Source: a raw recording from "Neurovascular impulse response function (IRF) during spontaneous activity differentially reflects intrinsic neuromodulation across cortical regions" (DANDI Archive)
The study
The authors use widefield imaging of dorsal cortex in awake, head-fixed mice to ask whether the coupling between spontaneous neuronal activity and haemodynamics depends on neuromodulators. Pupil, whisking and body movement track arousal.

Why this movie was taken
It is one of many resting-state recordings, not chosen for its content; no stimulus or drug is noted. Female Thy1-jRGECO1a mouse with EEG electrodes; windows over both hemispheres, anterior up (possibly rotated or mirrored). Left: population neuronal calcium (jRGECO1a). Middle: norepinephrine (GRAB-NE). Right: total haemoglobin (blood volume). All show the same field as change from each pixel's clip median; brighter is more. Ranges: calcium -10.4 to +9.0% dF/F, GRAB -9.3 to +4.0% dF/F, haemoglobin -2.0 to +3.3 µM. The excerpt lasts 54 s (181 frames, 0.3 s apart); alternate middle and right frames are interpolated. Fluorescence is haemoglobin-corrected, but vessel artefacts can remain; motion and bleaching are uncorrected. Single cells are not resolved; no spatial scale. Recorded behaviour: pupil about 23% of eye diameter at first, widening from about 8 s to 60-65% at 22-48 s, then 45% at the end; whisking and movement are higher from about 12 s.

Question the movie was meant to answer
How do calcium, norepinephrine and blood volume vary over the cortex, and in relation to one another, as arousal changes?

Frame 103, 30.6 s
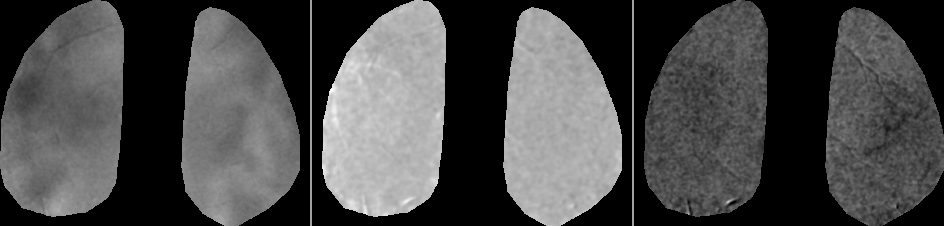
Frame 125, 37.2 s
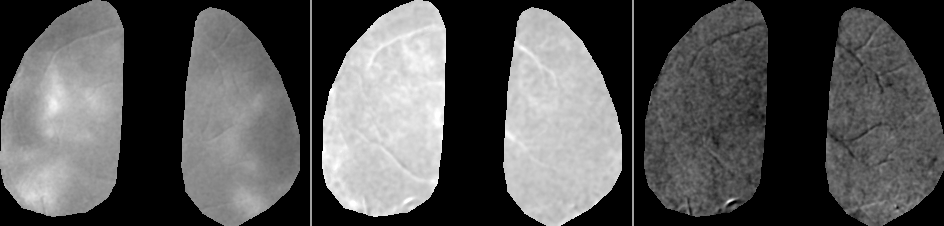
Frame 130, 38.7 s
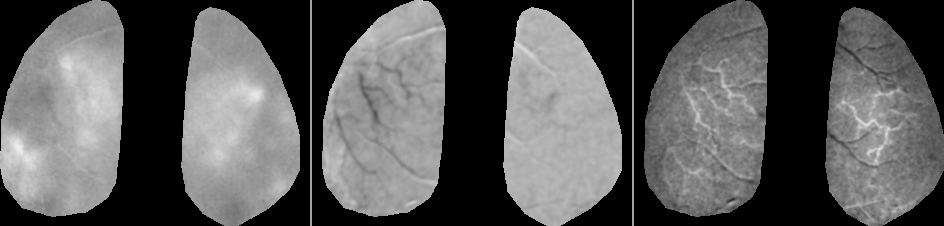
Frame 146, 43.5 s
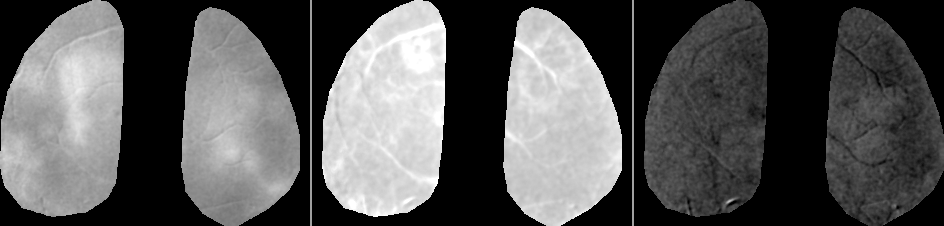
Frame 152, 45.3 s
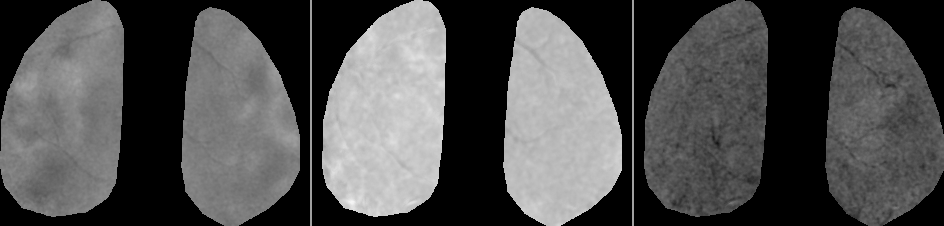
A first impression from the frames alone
The vessel segment that dilates during surges becomes selectively dark in and after high arousal. Seen: in the close-up, one bifurcating segment is bright at 5.1-6.0, 18.3 and 38.4-41.4 s. The same segment is darker than nearby tissue at 26.1 and especially 30.6 s, and again at 43.5, 49.2, 50.7, 52.2 and 54.0 s. The dark course at 30.6 s overlaps the earlier bright tree, including its lower branch. Inference: this is more specific evidence for arteriolar constriction than a general fall in blood volume, because one branching vessel swings both ways around its own median. The dark state comes well after GRAB-NE reaches its plateau, is interrupted by the 38.4 s filling, and persists as the pupil narrows. That suggests slow constriction beneath fast dilation. Some symmetry about the clip median is expected for any strongly fluctuating vessel, so timing is the informative part.

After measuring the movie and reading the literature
Artery dims after surges; cause undecided
In one mouse recording, one fork of a branching brain-surface vessel that fills with blood during activity bursts was dimmer than before once the mouse had become aroused, but the recording cannot say whether the chemical norepinephrine or a normal after-effect of the bursts caused it, and other, vein-like vessels darkened too.

The test that would decide this, adrenergic blockade or several arousal transitions, cannot be run here; this is one transition in one mouse, and model comparison does not choose between the causes.

Arousal brings neuronal bursts, which dilate arterioles, and norepinephrine, which can constrict them. The first reader saw a branching surface vessel fill during bursts and turn dark after arousal, and inferred slow constriction. The dark state is real at one fork: the bifurcation is darker than nearly all shifted outlines in 0 of 15 low-arousal samples, 16 of 16 at 24.6-33.6 s and 15 of 19 at 43.2-54 s; the lower branch in 0, 12 and 9. It overlies the filled tree at 30.6 s and survives motion regression. It is not a property of the whole tree: only 2 of 5 segments behave so throughout, and the medial branch is darkest before arousal (13 of 15).

After 43 s most dark lines lie on other vessels, running to the midline, already dark while the tree is bright. I infer veins. One abuts the bifurcation, so its late signal may be mixed. Motion doublets also colour several quoted frames. Similar slow vein-like darkening occurs in 2 of 5 other movies, one with a narrowing pupil, which favours elapsed time or drift. In this clip, however, it also follows smoothed GRAB-NE, even after detrending (r -0.67).

As to cause, a calcium response with a late undershoot fits the segment (R2 0.59-0.60) and leaves slow GRAB or pupil almost nothing to add; the segment also recovers partly by 33-37 s while GRAB-NE is high. But under nested cross-validation this model (-0.31, 0.34, 0.23) and single-lobed calcium plus slow GRAB (-0.03, 0.28, 0.30) are equal within their instability. The undershoot kernel transfers poorly to this mouse's other clip, and dips followed 2 of 2 fillings at high GRAB-NE but 0 of 1 at low, as constriction would predict; the first burst was also shorter. Neither mechanism is shown.

Processing matters. Each pixel's median sets zero, alternate frames are interpolated, peaks at 5-6 s are clipped and frames are unregistered. These can exaggerate symmetry and edges but do not create the fall from low arousal; slow drift could create the vein-like part.

The dataset record already reports norepinephrine-associated vasoconstriction, and the nearest paper opened discusses it for evoked arteriole responses in awake mice (PMC10923894). What would be new, constriction confined to particular pial branches, rests on 2 of 5 segments in 1 movie and did not recur in the one weak test available.

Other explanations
A. Slow noradrenergic constriction beneath fast dilation (first reader). For: the dip follows only the two high-NE fillings; monophasic calcium alone fails (nested CV -1.21, -0.64, -0.22) and slow GRAB rescues it; upper plus medial branches gain from pupil when 37-43 s is excluded (R2 0.54 to 0.62, negative weight). Against: over biphasic calcium, slow GRAB does not help the segment, and the tau-6 s GRAB weight is positive, the wrong sign for constriction (+0.07); the dip shrinks from -0.27 to -0.10 by 33-37 s while GRAB stays high (0.23, 0.45); the medial branch does the opposite. Slow GRAB does help adjacent-tissue HbT (non-nested CV -0.13 to 0.37), so a diffuse effect fits as well. About 35%.
B. Motion. For: PC1 and PC4 are edge doublets with large scores in quoted late frames. Against: motion regression leaves both dips. Shapes the late pictures; about 5% as cause of the branch dip.
C. Slow venous fall or instrumental drift. For: 2 of 5 other movies show it without rising arousal. Against, in the main clip: the vein-like component follows tau-6 s GRAB as well as time (r -0.96, -0.94), keeps r -0.67 with GRAB and -0.65 with pupil after linear detrending, and for one traced vein GRAB fits as well as a line (R2 0.57, 0.58). An arousal part is not excluded.
D. Median subtraction and clipping: set the zero and cap the 5-6 s peak but cannot create the fall from low arousal; under 10%.

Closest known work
Nearest: dandiset 001543 record (opened): same data; norepinephrine-associated vasoconstriction alongside calcium-driven changes. Left as new: only whether particular pial branches, rather than diffuse tissue, carry it, which is unproven here.
PMC10923894 (opened, passages): nearest paper opened; awake two-photon barrel cortex, noradrenergic effects on stimulus-evoked arteriole dilation, discusses NE constriction redistributing flow. Differs: evoked, not a spontaneous arousal rise.
PMC7758068 (opened, passages): arterioles and HbT change together and constrict rapidly on waking; sleep-wake, faster.
PMC11931294 (opened, passages): early HbT fall in large draining veins at locomotion onset before pial vessels rise; resembles dark midline vessels with a bright tree at 38-41 s, but brief and movement-locked.
PMC12516802 (opened, passages): review of NE constriction and flow redistribution.
PMC11177117 (opened, passages): widefield method; no such result in passages read.

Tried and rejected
Motion as cause of the 25-33 s dip: rejected by regression. Noise: rejected by shifted outlines. Unsmoothed GRAB regressor: untrustworthy, since GRAB dips at the HbT peaks near 5.4 and 19.2 s and GRAB-HbT changes correlate -0.30. My earlier claim that biphasic calcium beats a calcium plus GRAB account: withdrawn after nested cross-validation. My earlier wording that late darkness is weak on the bifurcation's neighbour branch: revised to 9 of 19 samples. Late vein darkening as purely non-arousal: not established in the main clip. Positive control: the same traces detect the visible fillings. Cannot be run here: adrenergic blockade, other arousal transitions of this run, two-photon diameter, independent artery/vein identification.

